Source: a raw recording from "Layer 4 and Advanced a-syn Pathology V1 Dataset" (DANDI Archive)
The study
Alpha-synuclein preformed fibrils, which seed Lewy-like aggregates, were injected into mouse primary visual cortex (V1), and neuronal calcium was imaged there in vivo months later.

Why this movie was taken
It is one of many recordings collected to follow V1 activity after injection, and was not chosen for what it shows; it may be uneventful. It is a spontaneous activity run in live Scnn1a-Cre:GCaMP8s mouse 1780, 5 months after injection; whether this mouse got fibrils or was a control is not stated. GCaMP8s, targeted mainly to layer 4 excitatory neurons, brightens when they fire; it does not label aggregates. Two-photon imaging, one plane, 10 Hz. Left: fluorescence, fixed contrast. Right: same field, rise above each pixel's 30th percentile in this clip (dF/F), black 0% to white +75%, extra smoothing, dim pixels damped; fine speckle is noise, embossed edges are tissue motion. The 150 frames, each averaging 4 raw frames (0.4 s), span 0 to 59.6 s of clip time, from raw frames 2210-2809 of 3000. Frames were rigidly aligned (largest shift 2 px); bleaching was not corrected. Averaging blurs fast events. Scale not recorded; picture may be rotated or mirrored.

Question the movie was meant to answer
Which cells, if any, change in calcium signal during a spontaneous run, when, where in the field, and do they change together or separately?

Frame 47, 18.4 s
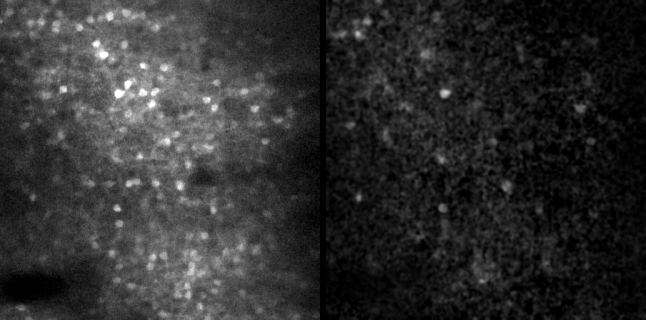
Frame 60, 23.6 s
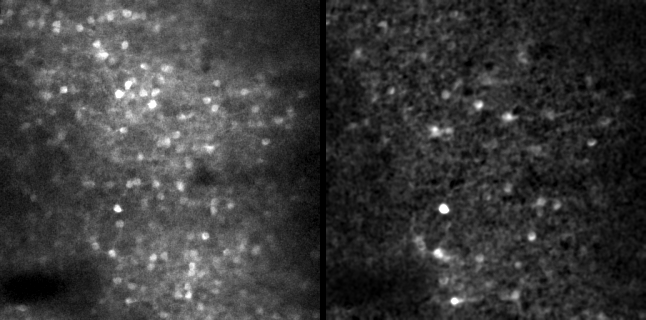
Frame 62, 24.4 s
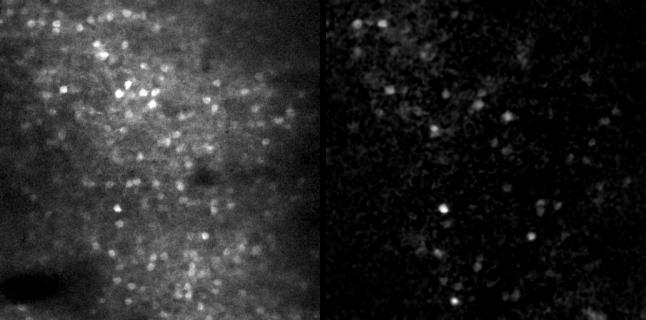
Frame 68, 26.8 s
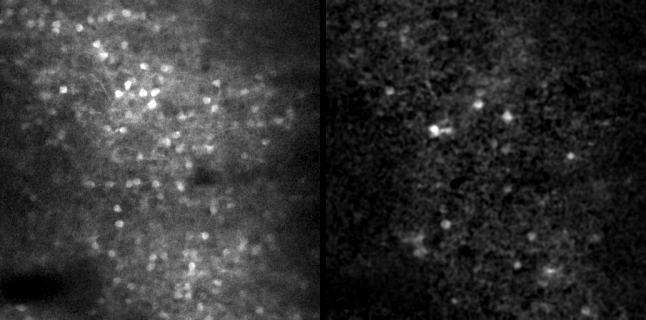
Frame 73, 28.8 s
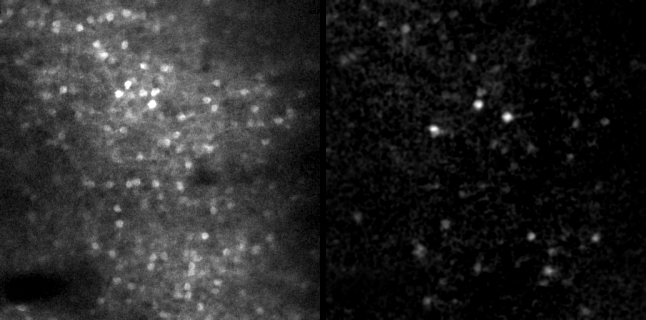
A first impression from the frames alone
Three neurons repeat a joint bout, then switch off unequally. Seen: the three rise together at 23.2-23.6 s, dip, and are jointly bright again at 27.2-28.8 s while neuropil falls. By 30.4 s one central soma remains bright while the other two are weak. Inference: shared input may set the onset, while each cell's own spiking or calcium clearance sets the offset. A common thalamic or recurrent drive is plausible, but connection is not shown. The repeat came within a few seconds, so both bouts may belong to one slow event.

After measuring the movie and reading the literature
Three nearby neurons share one long active spell
In one minute of a mouse's spontaneous visual-cortex activity, three nearby cells stayed active together for about eight seconds with two peaks, then faded together, except that one cell brightened again briefly on its own.

The tests that would establish a repeating, commonly driven assembly could not be run: the other 2,400 raw frames, 10 Hz timing, behaviour and stimulation are not available. In the one other clip of the same field, a grating run, the trio was silent (at most 13 % above background). The claim kept is narrow: three cells, one joint spell, one clip.

That spell is real. Blind detection found 93 active regions, and the most correlated triplet was exactly this trio (lowest pair r 0.90; best in 1,000 shuffles 0.88; p 0.001), with or without the population average. None of the other triplets among the 30 most active cells matched its correlation or its 14 jointly bright frames. Signals are soma-shaped and image shift was 0.3 px or less.

Details change. The cells cross 30 % within 0.8 s, at 22.4-23.2 s. B had its own earlier transient at 19.2 s. The 'two bouts' are two peaks of one event: all three stay above 15 % from 22.4 to 30.8 s, and the dip is deepened by field-wide dimming. The unequal switch-off is not an offset difference. The three fall in parallel to 47-50 % at 29.6 s, then B alone rises 20 points, against a quiet-period SD of 3.4. A neighbour 14 px from A flashes just before it and is easily mistaken for it. At least two more cells follow the trio.

Against this reading: without the clipped frames r drops to 0.85, inside the shuffle range though above its 95 % point. Outside the spell a correlation of 0.50 remains, but on signals of at most 27 %; it hints at recurrence without showing it.

Could processing have made it? Four-frame averaging hides sub-0.4-s order, so simultaneity is only that good. The display ceiling flattens the second peak and somewhat raises r. The 30th-percentile baseline and the 60-s excerpt make a single spell stand out and cannot show repeats. None of these would select three separate somata, 31-74 px apart.

Shared input to a small subset is inference; thalamic, recurrent and arousal sources are untested. Injection status is unknown, so nothing is said about pathology. Comparable triplets exceed shuffle in four of four other movies, three of four after mean regression. The nearest paper opened, PMC8376248, already describes spontaneous and transient ensembles in mouse V1 layer 2/3; what is left is one example in putative layer 4 cells. No source paper was found. Real, ordinary, modest interest.

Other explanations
1) Chance overlap of independent long transients: unlikely, about 10 %. p 0.001 against the best triplet of shuffles, but it is one event in 60 s, shuffles assume stationarity, and the r without clipped frames lies inside the null range.
2) Arousal or movement engaging a susceptible subset: a candidate cause of the shared spell, not an alternative to it; untestable here. Population-mean regression leaves r at 0.894, against a field-wide state only. Field-wide co-activity never exceeded chance in this clip (max 16 cells, null 95 % 17).
3) Brightness, neuropil or motion artefact as the whole signal: about 3 %; soma-confined, shifts 0.3 px or less, survives normalisation. Accepted for part of the dip.
4) Unequal calcium clearance setting the offset: not supported, about 5 %; parallel fall, then B re-rises. Fitted decay times disagree between methods (2.2-5.9 s), so equal clearance is not proved either.
5) Fibril pathology: untestable; injection status and aggregates unknown.

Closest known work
Nearest: PMC8376248 (opened in part). Spontaneous co-active ensembles in awake mouse V1 by two-photon calcium imaging, some seen in only one session. Same kind of event; differs in layer 2/3, GCaMP6, and tracking across days. What is left as new is only a single example in putative layer 4 cells with GCaMP8s.
PMC4338011 (opened in part): spontaneous pairwise calcium correlations in V1 layer 2/3, strongest between nearby cells; awake versus anaesthetised. The trio is also compact (pairs 31-74 px apart; 2.6 % of random triplets as compact), but scale is unrecorded.
PMC8643497 (opened in part): fibril-seeded mice, S1 layer 2/3, 10 Hz; more spontaneous activity, no change in stationary correlations or transient kinetics, higher correlation during whisking. Differs in area, layer and injection site, and has known groups.
PMC6971207 (opening only): layer 4 V1 imaging of stimulus plasticity, not spontaneous ensembles.

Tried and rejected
My own first reading that B, C and A start seconds apart: withdrawn; at 30 % they start within 0.8 s, and B's early rise is a separate transient. Left-panel soma trace for B: saturated; flank and dF/F panel used. Dip at face value: coincides with field-wide dimming. Decay constants: method-dependent on 5-9 points. Dark-vessel test for additive light: uninformative, 95 % of its pixels clip at zero. Matching the trio in 16239304: field differs. Per-peak tests: trio min r 0.74 and 0.64, random triplets reach these 0.10 % and 0.08 % of the time, but the trio was chosen for these peaks, so they are descriptive. 200-shuffle test redone with 1,000 shuffles and close duplicates removed. Not run, because data are missing: the other 2,400 raw frames, 10 Hz timing, behaviour, stimulation.

